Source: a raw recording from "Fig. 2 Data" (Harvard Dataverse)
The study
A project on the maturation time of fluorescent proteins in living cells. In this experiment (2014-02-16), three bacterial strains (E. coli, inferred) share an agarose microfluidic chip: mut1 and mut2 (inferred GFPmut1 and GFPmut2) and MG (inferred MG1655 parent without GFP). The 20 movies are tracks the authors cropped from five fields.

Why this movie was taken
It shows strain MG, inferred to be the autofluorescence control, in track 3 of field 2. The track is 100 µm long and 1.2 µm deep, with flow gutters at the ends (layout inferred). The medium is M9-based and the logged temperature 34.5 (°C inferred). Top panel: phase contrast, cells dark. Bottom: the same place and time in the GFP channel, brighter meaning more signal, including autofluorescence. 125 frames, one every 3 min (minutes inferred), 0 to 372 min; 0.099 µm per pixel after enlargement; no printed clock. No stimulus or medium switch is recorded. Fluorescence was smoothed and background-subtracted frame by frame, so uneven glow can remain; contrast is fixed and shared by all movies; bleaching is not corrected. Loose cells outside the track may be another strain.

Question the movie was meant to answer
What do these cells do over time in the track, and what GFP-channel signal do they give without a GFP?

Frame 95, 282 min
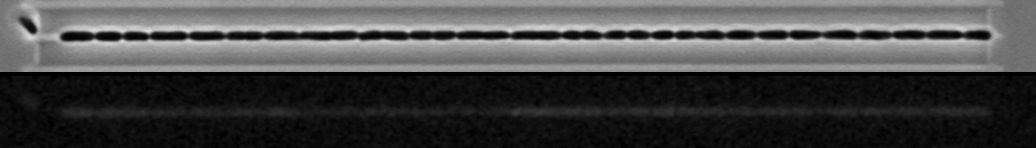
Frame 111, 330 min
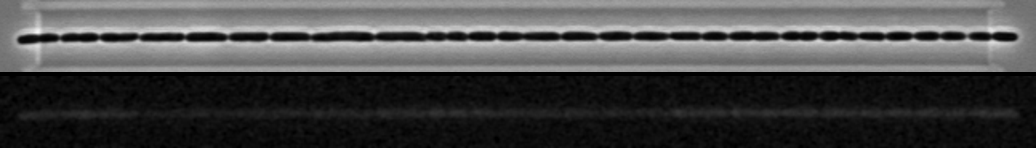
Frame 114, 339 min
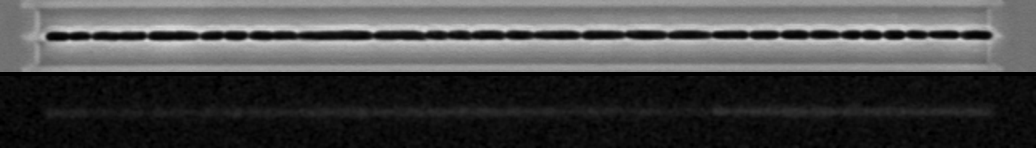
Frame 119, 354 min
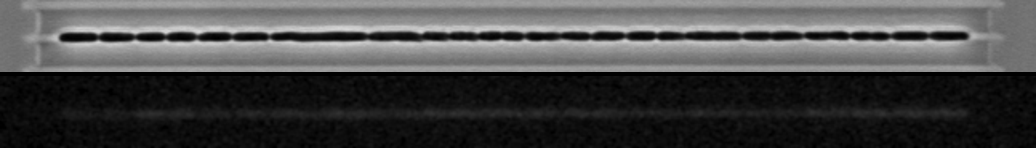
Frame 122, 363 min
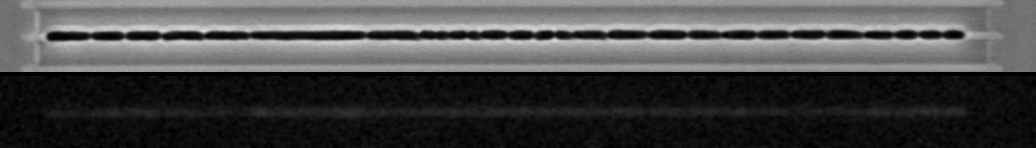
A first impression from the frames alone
Two sisters both miss division, then one grows without dividing to about 13 µm while the other stops at about 5 µm. Seen: the sisters separate by about 282 min, and both grow normally (doubling about 35 min) to about 4.8 µm by 315 min without dividing. One then barely lengthens for nearly an hour. The other keeps extending at its arm's rate (about 9 µm at 354, 11 at 363, 13 at 372 min) with no clear septum. Known: SOS induction or FtsZ shortage blocks septation while elongation continues, and a faulty chromosome share can leave unequal sisters. Inference: both divisions fail at about the same time, so the fault probably dates from the mother or from birth, and only its consequence differs. The arrested cell grew for about a full doubling first, which fits poorly with a cell that lost its chromosome entirely at birth. Delayed damage, toxin action or a broken chromosome fit better. Sharing one junction argues against nutrients or compression as the cause. It is one event, so the frequency is unknown.

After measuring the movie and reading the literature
Sister bacteria: one stops, one grows without dividing
In one pair of sister bacteria, both grew normally for about half an hour after birth, and then one almost stopped growing while the other kept growing at normal speed without dividing and reached about 13.7 micrometres.

What cannot be tested comes first: the movie has no marker for DNA, the SOS response, FtsZ or toxins, the event occurs once, and the recording ends before either cell's fate is known. The cause is therefore inference.

What is seen is clear. In this track of presumed wild-type E. coli, one mother divides at about 282-288 min into two cells lying where the two outward-moving arms of the file part. Tracing every boundary shows that they are sisters. For half an hour they are nearly identical: 2.6 and 2.9 µm at 285 min, 4.75 and 4.85 µm at 315 min. Then the right sister stops within about one frame of 312 min, falling from 1.68 to 0.15 doublings per hour. The left sister keeps 1.57 doublings per hour and reaches 13.7 µm without a septum.

This is unusual. Among 349 sister pairs followed for an hour after birth in six movies, only this pair has a member below 0.3 doublings per hour in the second half hour, and its sister difference, 1.30, exceeds the next largest, 0.89. The sample favours slow-moving cells.

The first reader treated both cells as failing division together. The right sister, though, had begun a mid-cell dip of a size that became a septum in 125 of 126 cases with known outcome in this movie. Its failure to divide may just follow from its growth stop. The dip later fell to 7-10%, which is ordinary for cells of that length, so I do not claim a lasting furrow.

Some measurements go against a purely internal cause. The cells to the right, from another mother, are slow too (0.8-0.9 doublings per hour). Growth near the parting point is lower in four of six movies, one of them distorted by dead cells, and not lower in two. Against this, the left sister touches the arrested cell and grows normally.

No other movie shows the pair. One, of the same strain label, has an aunt and niece that stop at similar length without a filament. Long cells occur in four of five other movies, and their 17 measurable neighbours all grew normally, though they were not shown to be sisters.

I favour a shared fault from the mother, probably chromosomal, at about 45%. Coincidence and local conditions remain at about 20% each. The nearest paper I opened shows one daughter stopping and the other dividing in recB mutants. The delayed arrest paired with a non-dividing sister is what I did not find in print; the search was limited, and the source paper could not be opened.

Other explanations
1) Two unrelated events in adjacent cells, about 20%. For: long cells occur without an arrested neighbour in 4 other movies and arrest occurs without a filament in FOV001-001. Against: both are rare, and here they coincide in one sister pair within minutes.
2) Local environment or mechanics at the stagnation point, about 20%. For: R's right-hand neighbours are slow, and near-stagnation cells have lower median growth in this movie (1.22 vs 1.67) and in other2 (1.40 vs 1.90, but inflated by stuck dead cells), other5 (1.50 vs 1.61) and other7 (1.80 vs 1.88). Against: other3 (1.94 vs 1.88) and other4 (1.88 vs 1.87) show no slowing; L touches R and grows normally; R does not shorten. An arrested cell also helps to set the stagnation point, so direction is ambiguous.
3) Heritable slow-growth or ageing state in the local family, about 10%. For: slow intervals of 0.33-0.39 doublings/h occur earlier in this movie; autofluorescence follows lineages. Against: R's stop is abrupt after normal growth.
4) Segmentation or overlap (R's end sliding beneath its right neighbours, whose junction is slanted), under 5%. R's outline is continuous and its length flat over 20 frames. Depth cannot be seen.
5) Light damage from repeated imaging as origin of a lesion: not testable; overlaps with the best explanation.

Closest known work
Nearest opened: PMC5638614 (passages). In E. coli recB, terminus DNA is lost in one daughter at division; that daughter stops growing and does not divide, while the other divides again. Same: one sister stops, the other grows. Differs: repair mutant, arrest follows division, the growing sister divides rather than filaments. It also reports division delayed by over an hour in dif/xer cells with a chromosome dimer. Left as new: arrest delayed to the first division size, paired with a non-dividing, normally elongating sister, in a presumed wild type; n=1.
PMC5862497 (not opened; abstract): a viable and a dead cell after terminus breakage in recBC, inherited.
PMC9136515 (opened, passages): spontaneous high-SOS cells in wild type and filamentous lineages with delayed or arrested division; fits L. No sister pairs in the passages read.
PMC3809393 (opened, passages): spontaneous breaks about 0.02 per division; cells with a GamGFP focus did not divide further. No opposite-fate sisters in the passages read.
PMC10127611 (opened, passages): YfiN can block septal invagination or arrest growth; another route to either fate, not in sisters.
PMC6028544 (opened, passages): efficient break repair; no matching event in the passages read.
PMC5369309 (opened, passages): defines filamentous cells by length; no sister comparison.

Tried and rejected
Closed septa inside the long rod: rejected, internal peaks at or below 12. Cells not sisters: rejected by tracing. Duplicated consecutive frames: none (differences 4.8-9.4). Compression shortening R: no. 'R's furrow partly relaxed and persisted', in my first draft: withdrawn, because 7-10% is the ordinary dip at that length. 'Filaments in all five other movies', in my first draft: wrong, it is four of five. GFP channel: L's right end reaches 28.8 against a track mean of 18.7 while R is 18.2 in the last five frames; small, noisy and lineage-dependent, so not used. A non-dividing dip flagged in FOV001-006 (frame 203) has flanking boundaries that move apart later, so it was not counted.
Image handling: phase images are enlarged 1.6x and not averaged over time; interpolation can blur a septum but cannot create a 57-min divergence in length. The authors' crop ends at frame 125, so neither final fate is known, and the choice of deposited tracks may bias frequency. Pair counts favour slow-moving cells, because fast ones leave the track, and linking is automatic; pairs beside the dead cells in FOV001-001 were excluded.

